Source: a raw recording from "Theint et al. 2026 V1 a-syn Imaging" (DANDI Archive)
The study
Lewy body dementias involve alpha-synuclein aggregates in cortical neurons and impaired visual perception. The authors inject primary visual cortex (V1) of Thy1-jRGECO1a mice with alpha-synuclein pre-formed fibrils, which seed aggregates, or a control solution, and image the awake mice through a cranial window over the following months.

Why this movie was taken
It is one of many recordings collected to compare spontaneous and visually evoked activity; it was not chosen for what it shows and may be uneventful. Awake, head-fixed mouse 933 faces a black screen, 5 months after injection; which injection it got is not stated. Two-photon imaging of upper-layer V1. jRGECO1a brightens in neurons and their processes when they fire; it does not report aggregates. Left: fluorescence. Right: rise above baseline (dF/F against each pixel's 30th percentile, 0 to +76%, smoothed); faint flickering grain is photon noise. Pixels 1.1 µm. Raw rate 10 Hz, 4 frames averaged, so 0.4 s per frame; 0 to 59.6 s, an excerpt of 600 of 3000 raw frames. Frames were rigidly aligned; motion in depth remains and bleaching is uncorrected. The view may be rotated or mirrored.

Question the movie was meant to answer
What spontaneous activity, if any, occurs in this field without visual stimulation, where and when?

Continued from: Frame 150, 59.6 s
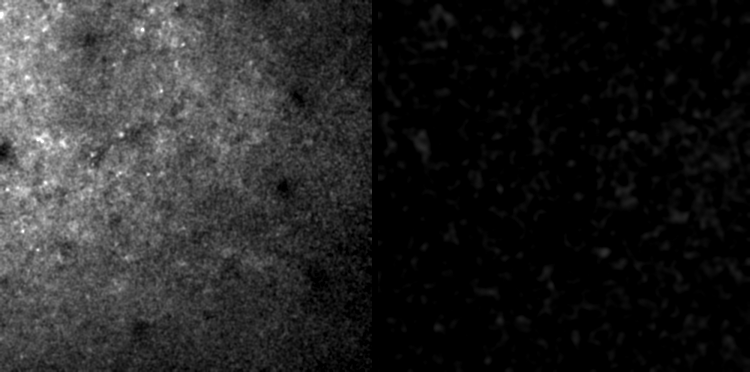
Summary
Upper-layer V1 neurons keep firing without patterned visual input, through recurrent, thalamic and arousal-related drive. Each spike bout admits calcium, which brightens jRGECO1a until pumps and exchangers clear it; in Thy1-jRGECO1a lines the signal halves in about 0.11 to 0.18 s after visual responses [PMC6181368], so falls within one frame are expected and signals lasting a second or more imply continued firing. In this field, activity was mostly sparse: single cells or dendrites rose for a frame or a few, separated by near silence (for example 11.2 and 33.2 s).

Two large volleys broke this pattern. In the first, one neuron was already active at 0.0 s, several joined at 0.4 s, four somata were bright by 1.2 to 1.6 s, neuropil rose by up to 21%, and all had declined by 2.8 s. In the second, many of the same somata rose at 33.6 s, neuropil rose by 10 to 12%, a late neuron peaked at 35.2 s, and little remained by 36.0 s. Smaller volleys at 14.4, 48.4 and 54.0 to 54.4 s drew on the same cells, and a different small grouping fired at 23.2 s. The focal plane moved through most of the first volley and late in the second, but not at the second's onset or in the small volleys built on the same cells.

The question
The movie answers this largely. Spontaneous activity clearly occurs, in scattered somata and compact sources that may be dendrites. Most distinct sources lie in the brighter half of the field, though weak signal could hide others in the dimmer half, where neuropil rises at least as much in most volleys. The best evidence is 33.6 to 35.2 s and 48.4 to 48.8 s for volleys, and 18.0, 30.4, 42.4, 56.4 and 58.0 s for isolated events with raw-fluorescence matches. The whole-field neuropil rise at 33.6 s occurred in focus and is probably real; that of the first volley is less certain in size. Firing order within 0.4 s, the cause of the volleys and cell identity cannot be determined. One minute from one mouse, with injection unknown, says nothing about any effect of alpha-synuclein.

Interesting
1. The same somata recur across volleys, and in a consistent order. One strong pair joins all five, others join some, one ring-like neuron peaks after them in three (first, second and 48.4 s), and a small source fires only as the two large volleys end. After excluding the first volley, joint activity of its members exceeded that of time-shifted traces (about 12 frames against 5 expected, p about 0.01). This suggests a recurring ensemble, as described in spontaneous activity of layer 2/3 visual cortex in awake mice [PMC8376248]. Confidence is moderate: seven cells and one minute are few, and the test used cells picked by eye. The full recording, or optogenetic stimulation of one member, would test it.

2. Both large volleys coincide with movement in depth, yet in the second the neurons fired about 0.8 s before focus shifted. Depth shifts of several microns accompany running in head-fixed mice [PMC7318612], so the mouse may have moved during the volleys, with activity not produced by the shift. Running alone may be a weak drive: without light, excitatory V1 neurons were largely unresponsive to locomotion [PMC5030095]. Confidence in the order is moderate, in the cause low. Pupil, running and depth tracking would separate these.

3. Some fine puncta stay bright through quiet and active periods. They may be lysosomal sensor, which jRGECO1a forms in these lines [PMC6181368], or autofluorescent lipofuscin, rather than active synapses. Confidence is moderate that they are not firing-related, low on identity. Spectral imaging and LAMP1 staining of the same tissue would help; they should not be taken as aggregates.

